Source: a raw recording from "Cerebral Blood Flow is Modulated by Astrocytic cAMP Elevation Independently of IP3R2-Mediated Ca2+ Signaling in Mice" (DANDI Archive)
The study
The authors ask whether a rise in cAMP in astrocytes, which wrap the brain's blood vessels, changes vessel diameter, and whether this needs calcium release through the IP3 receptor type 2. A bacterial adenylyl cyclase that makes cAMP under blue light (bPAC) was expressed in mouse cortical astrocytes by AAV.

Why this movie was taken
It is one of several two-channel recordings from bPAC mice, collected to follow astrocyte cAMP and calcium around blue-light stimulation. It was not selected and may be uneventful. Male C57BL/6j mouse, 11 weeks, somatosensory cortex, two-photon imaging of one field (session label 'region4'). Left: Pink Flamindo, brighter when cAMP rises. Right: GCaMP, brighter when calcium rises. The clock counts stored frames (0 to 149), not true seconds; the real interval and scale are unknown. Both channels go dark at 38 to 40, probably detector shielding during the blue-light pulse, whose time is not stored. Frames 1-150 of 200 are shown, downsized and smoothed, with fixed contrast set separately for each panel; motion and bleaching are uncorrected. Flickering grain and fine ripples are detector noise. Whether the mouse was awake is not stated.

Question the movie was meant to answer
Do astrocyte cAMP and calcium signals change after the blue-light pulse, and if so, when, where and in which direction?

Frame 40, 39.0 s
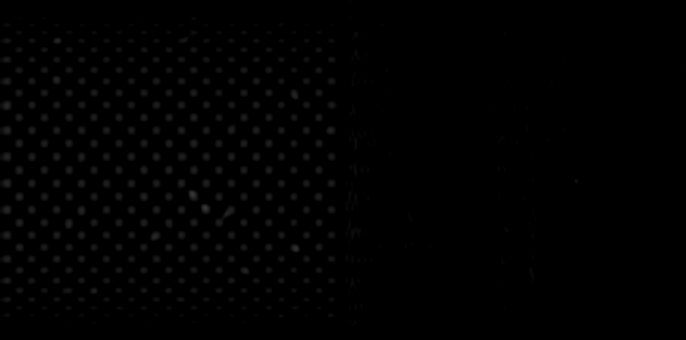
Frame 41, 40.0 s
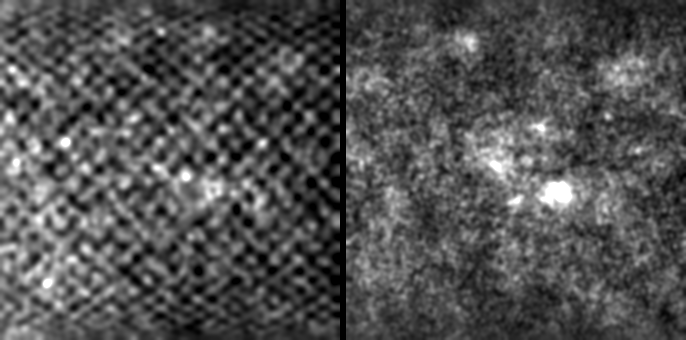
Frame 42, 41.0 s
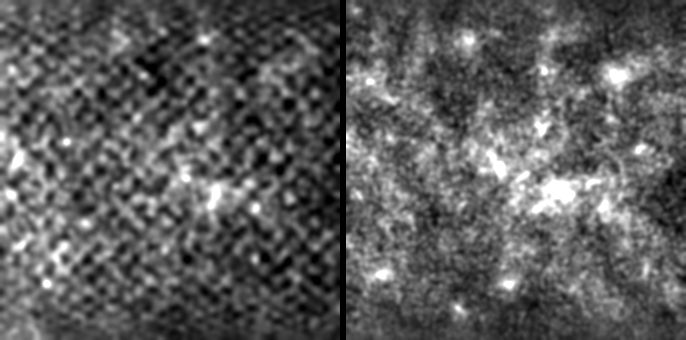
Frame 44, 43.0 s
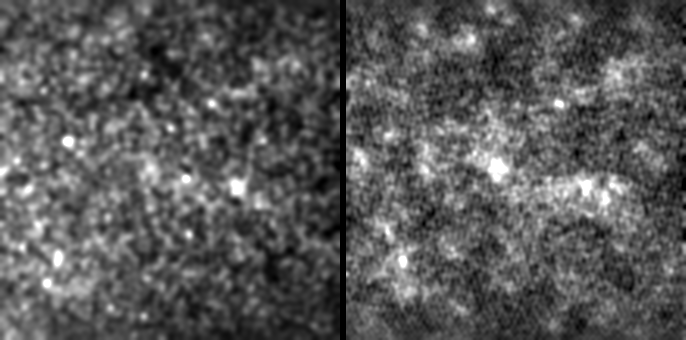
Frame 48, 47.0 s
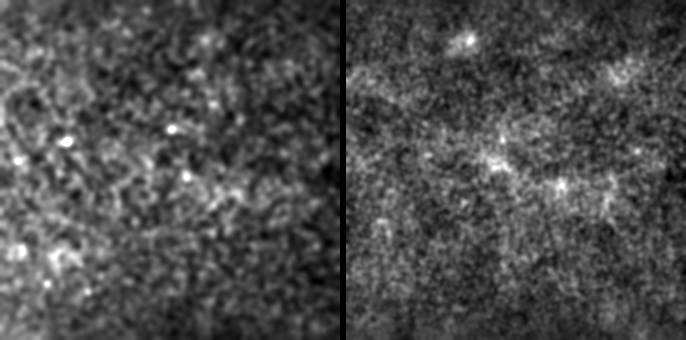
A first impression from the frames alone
Field-wide calcium surge after the blackout, with soma-to-process order inside one astrocyte. When signal returns at 40, the lower central soma is already very bright in GCaMP while its side processes are not. The processes peak at 42 to 43 as the soma declines, while the rest of the field rises almost together without a front. A shared trigger (bPAC-made cAMP, or arousal by the light acting through Gq and IP3) combined with local spread in one cell would give this. In sensory responses reported elsewhere, processes often lead the soma, so a soma lead would be unusual. The start may have been missed in the dark frames, so the apparent lead could be only the visible part of the sequence.

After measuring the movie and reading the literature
Post-flash calcium surge is real; soma-first order unrepeated
After the dark frames that probably hide a blue-light pulse, calcium rises across the whole astrocyte field in all five recordings from two mice, but the delay from one cell body to its right-hand branches, clear in this recording, was not reproduced in the two other recordings of the same cell.

The order test failed its repeat, and the cause could not be tested: no light-only two-photon recording, knockout, pulse time or frame interval is available here.

What is real is the surge. When signal returns, calcium across the field rises by about half and falls back within some six stored frames, over ten times the resting scatter and without sideways shift. It follows the main blackout in 5 of 5 bPAC two-photon recordings, from two fields in two mice. In one recording an additional one-frame blackout had no rise after it, so shuttering alone did not produce it there.

In this trial the lower central soma is near maximal at once and the right-hand processes follow by roughly one frame. Clipping by the display exaggerates this but does not create it: pixels that never clip keep the lag. Raw data were smoothed, downsized and given fixed contrast, and each stored frame may itself be an average, so finer timing is lost.

The narrower picture does not support spread from soma to processes. In calcium the upper process is as early as the soma, although the red channel leaves that open, and no ordered outward march can be shown. Recordings 348 and 350 contain the same cell. In 348, where the first frame catches the same phase of the rise, the processes do not lag and the intervals exclude the delay seen here. In 350 the onset is mostly hidden: centroids show no lag, but two processes are further from their peak in the first frame, which leans the reader's way. So the lag appears in 1 of 3 trials. Among bright blobs, cores lead their surroundings in 2 of 6 in this movie, 1 of 9 and 0 of 9 in its repeats, and 4 of 10 and 1 of 10 in the other mouse. The 4 of 10, and partly repeating timing maps, do suggest a small tendency for some regions to start earlier, which depth or expression could explain.

I infer a shared trigger with patchy delays. Such heterogeneity is known from whisker stimulation (PMC7758506). The nearest paper opened, PMC8019746, already shows blue light raising calcium across astrocytes through a Gq opsin, and in opsin-negative neighbours with stronger light. Locomotion gives processes before soma (PMC10278990). Cortical light can act through sight in awake controls (PMC10487464), and startle raises calcium without detectable cAMP (PMC6981284), so arousal remains open beside bPAC. A lasting red residual in 351 and 350 but not 348 is too weak to decide.

The source paper could not be read; that it plots the surge is inference. What remains is an expected stimulation response and a one-trial timing difference.

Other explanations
1. Soma-to-process spread inside one cell (about 12%). For: one-frame delay to R1/R2/R3 in 351 surviving clipping removal; in 350 R2 and R3 are further from peak than the soma in the first frame (difference 0.32, 0.13-0.42), though clipping of the soma biases that way. Against: no lag in 348; centroid lags near zero in 350; no ordered march; membership of the processes in that cell is assumed.
2. Brighter or soma-like regions tend to start earlier. For: 347 has 4 of 10 cores leading and none lagging; brightness vs centroid rho -0.51/-0.48 in 347/344; timing maps repeat for 347-344 (rho 0.53, null -0.14 to 0.08) and 351-350 (0.32, null -0.17 to 0.21). Against: soma-likeness rho only -0.07 to -0.20; median core lead 0.12 frame or less outside 351; 351-348 and 350-348 maps within null. A small regional effect is likely real; depth or expression could cause it.
3. Clipping, smoothing, fixed contrast: inflate the first-frame/peak ratio, but not the sole cause in 351.
4. Motion or focus: under 5% for 40-44 (shifts up to 0.6 px; axial shift not measurable).
5. Arousal/visual response versus bPAC. Other field-wide calcium bumps (+20 to +37%) occur in 4 of 5 movies, before or after the blackout, favouring an ordinary state-linked event; but those in the three same-field movies come with shifts of 1.7-4.9 px, so motion may contribute. Unresolved.

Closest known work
Nearest opened: PMC8019746 (passages): brief blue light with the Gq opsin Opto-alpha1AR raises astrocyte calcium, with a mechanical shutter shielding detectors; strong light (1 s, 1 mW) also activated 274 of 358 opsin-negative astrocytes, later, largely suppressed by a P2 blocker. Same: light-locked field calcium surge. Differs: opsin, urethane; no soma-process order in passages read. What is left as new: only the same kind of surge with bPAC, which the source paper probably reports.
PMC7758506 (passages): whisker-evoked astrocyte calcium onsets vary from under 1 to over 8 s across compartments; closest to the patchy timing.
PMC10278990 (passages): in locomotion, distal processes precede soma by a median 4.7 s; opposite to the claim.
PMC6981284 (passages): air puff raises calcium without detectable Pink Flamindo cAMP; processes and somata have similar time courses with noradrenergic axon stimulation.
PMC10487464 (passages): cortical LED light in awake control mice dilates arterioles, attributed to seeing the light.
PMC5544736 (passages): bPAC with Pink Flamindo in HeLa cells.
PMC11089000 (abstract; the keyword read in a check returned only references): process-to-soma propagation in hippocampus.

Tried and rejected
Clipping as sole cause (never-clipped pixels keep the lag). Drift. Order of 12 ROIs repeating: 351-350 rho 0.18, 351-348 rho 0.14, not significant; 350-348 rho 0.63, p 0.03. Soma lead as a general rule: 2/6, 1/9, 0/9, 4/10, 1/10 bright blobs in 351, 350, 348, 347, 344. Blob sets overlap between movies of one field, so these are not independent cells. Spontaneous events as an order test: too noisy and moved 1.7-4.9 px; in 348 and 350 some process ROIs rise no later than the soma, in 348's late event the soma rises first with R2/R3 one frame later. Red residual as cAMP readout: after removing GCaMP-correlated change, about +7-10% for some 16 frames in 351 and about 12 in 350, none clear in 348; per-frame sd 3.4-4.9% and leakage is probably under-corrected, so weak. Movie 010 as light-only control: no obvious rise, but not comparable.

